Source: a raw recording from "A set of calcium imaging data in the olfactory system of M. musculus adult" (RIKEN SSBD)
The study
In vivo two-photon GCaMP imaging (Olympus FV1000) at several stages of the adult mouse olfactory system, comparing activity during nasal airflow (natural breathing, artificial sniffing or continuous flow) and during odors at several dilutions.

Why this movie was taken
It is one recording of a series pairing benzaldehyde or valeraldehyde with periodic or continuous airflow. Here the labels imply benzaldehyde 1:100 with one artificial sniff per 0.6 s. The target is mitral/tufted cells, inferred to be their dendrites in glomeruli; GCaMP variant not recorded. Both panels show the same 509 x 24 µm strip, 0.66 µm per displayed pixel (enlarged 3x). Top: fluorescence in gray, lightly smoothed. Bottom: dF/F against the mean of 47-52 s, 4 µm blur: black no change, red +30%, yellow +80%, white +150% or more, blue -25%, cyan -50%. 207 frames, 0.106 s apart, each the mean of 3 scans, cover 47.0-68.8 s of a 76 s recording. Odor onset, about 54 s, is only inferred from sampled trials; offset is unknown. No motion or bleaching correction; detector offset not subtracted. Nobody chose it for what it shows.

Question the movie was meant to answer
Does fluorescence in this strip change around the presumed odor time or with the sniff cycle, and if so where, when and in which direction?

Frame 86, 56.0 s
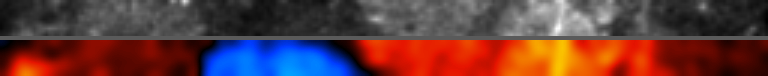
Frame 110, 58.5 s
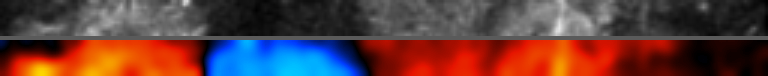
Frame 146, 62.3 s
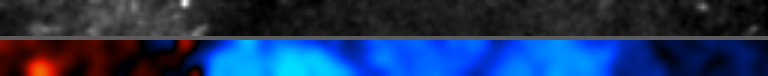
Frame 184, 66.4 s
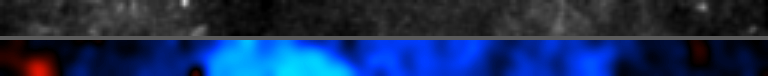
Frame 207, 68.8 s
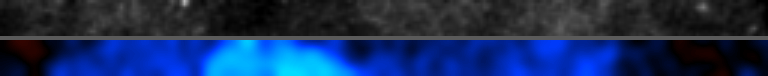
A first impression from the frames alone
The sniff rhythm slips by about half a cycle when the odor response ends. Seen: far-left crests keep the pre-odor 0.60 s clock during odor (58.1, 58.7, 59.4, 60.0, about 60.6 s). The next crest comes near 61.4-61.5 s, an interval of about 0.9 s. Later crests (62.1, 62.7, 64.5, 66.3 s) are again about 0.6 s apart but near antiphase to the old clock: 62.3 and 63.7 s are troughs where it predicted crests. My notes missed this slip. Inference: the sniff generator or valve may have paused or restarted at odor offset, or the tufts may have switched to a later part of the sniff, such as outflow carrying residual odor. It matters because the first sniff missed by the middle and right-of-centre tufts falls in this gap. That miss may be delayed airflow; their later silence is not explained by it.

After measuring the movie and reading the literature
After benzaldehyde, sniff pulses come half-cycle late
When benzaldehyde stops, several smell-processing units in the mouse brain keep pulsing once per artificial sniff but abruptly do so about a third of a second (over half a cycle) later, and the movies cannot settle whether the brain response or the sniff machine moved.

The test that matters most could not be run: no airflow or valve log exists, and the best substitute did not decide. I therefore confirm the slip but not its cause.

Seen: mitral/tufted dendrites pulse once per 0.6 s artificial sniff. Far-left tuft crests run at 0.6 s to 60.48 s; the next comes at 61.43 s, and 0.6 s spacing resumes. Against its pre-odor phase the tuft is 0.37 s late; sham breaks give about 0.01 s or less. The slip occurs in 2 of 2 periodic benzaldehyde trials and 0 of 2 valeraldehyde trials. At 63.9-66.4 s, 156 of 183 and 149 of 171 measurable columns are at least 0.2 s late; columns overlap and are not separate cells.

Averaging three scans per 0.106 s, 8-bit display and excerpting could blur timing by a fraction of a frame but not create a 0.37 s slip that is absent in valeraldehyde movies processed identically. Clipping touches under 0.1% of far-right pixels. Lost raw frames are unlikely, not impossible.

Untested: what moved. One region, at about 450-500 µm (14 columns in each trial), returns 0.04-0.08 s from its old phase while the others are about 0.3 s late. Motion correction and excluding the bright speck do not change this. It suggests that the airflow clock continued and the other dendrites answered later. The delay's shrinkage and the valeraldehyde trials agree.

Against it, a sign-free test fits the same region better as an inverted copy of the slipped rhythm at 63.9-66.4 s (R2 0.78 and 0.75, against 0.39 and 0.41), and about equally later. If it had become a suppressed responder, a slipped machine would look the same. Its waveform is too weak to show its sign, it is unreadable at 61.3-63.9 s, and it drifts earlier like the rest. I put a continuing clock at 55-60% and a pump or valve slip at 30-35%.

If the clock continued, residual benzaldehyde acting between sniffs is one candidate. In continuous airflow the tufts show no regular pulses after offset. PMC6597857, the nearest paper opened, suggests clean inhalation may remove nasal odor. Adaptation or inhibition is another; modelling in PMC5179112 lets inhibition shift phase. Neither was tested.

Odor-induced phase shifts are already known, reportedly from Iwata et al. 2017, the likely source, known here only through citing papers and possibly plotting this. What may be new is a large delay appearing only after benzaldehyde ends. A valve log, or one pressure trace, would settle it.

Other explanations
1. Sniff generator or odor-line valve paused or restarted at benzaldehyde offset (about 30-35%). For: abrupt, near-equal delays over most columns in 2 of 2 trials; shared later drift; far right fits an inverted, slipped rhythm. Against: 0 of 2 valeraldehyde trials; needs far right to change sign and land by chance near its old phase twice.
2. Inverted response (each sniff now suppresses tuft and others): not excluded, about 10%, and overlaps the favoured account (residual odor cleared by each sniff). Tuft keeps fast rise and slow fall, but its second-harmonic shape changed from -1.9/-2.0 to -1.0 rad, and later shape is too noisy.
3. Wrong period: excluded.
4. Lost or spliced frames: unlikely. No duplicate frames found in 98, smooth decay at 60.6-61.2 s, repeats in 99; a loss in the raw file cannot be excluded absolutely.
5. Post-odor clock tied to recording start: against, pre and post phases shift together by about 0.06-0.09 s between replicates.
6. Far-right signal is motion or neighbour bleed: controls leave its phase unchanged. The neighbour control misbehaves in valeraldehyde trials (+0.30, +0.285 s at 63.9-66.4 s), where signals are nearly collinear, so it is weak.

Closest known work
Nearest opened: PMC6597857 (passages): artificial inhalation with two-photon imaging; suggests clean-air inhalation can transiently remove nasal odor and suppress activity. Same: a route to activity out of step with inhalation. Differs: 0.25 Hz clean-air inhalation; no post-odor slip in passages read.
Iwata et al. 2017 (no PMC id found, NOT opened): per PMC12506969 (opened, passages), odors caused phase shifts that were lost without mechanical stimuli. Same: odor changes phase of airflow-locked M/T activity. Differs: here the large shift follows odor offset.
PMC7378796 (opened, passages): sniff-locking; no post-odor flip in passages read.
PMC5179112 (opened, passages): model in which glomerular inhibition shifts mitral phase; no odor aftereffect in passages read.
PMC3610170 (opened, passages): offset responses can come from sniff bursts; shows why a sniff log matters.
PMC3626767, PMC4208450 (not opened): retronasal odor; lead only.
Left as new, if the clock continued: a large delay appearing only after benzaldehyde ends and then shrinking.

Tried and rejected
First read as a global restart; then, in the report not filed, as a continuing clock at 80% from far-right phase. The sign-free template test went against that certainty, now 55-60%. Far-right second harmonic was too weak to tell excitation from inverted suppression (z 2.3 or less after odor). Motion regression and speck exclusion did not move far-right phase. At 61.3-63.9 s neither template fits far right (R2 0.00-0.09). At 63.9-66.4 s in movie 98 the edge sub-region (columns 245-254) was +0.22 s and 205-215 was +0.15 s, so far right is not uniform. An onset irregularity returning to the old clock in four trials was not pursued. Ten searches found no report of a post-odor half-cycle shift.

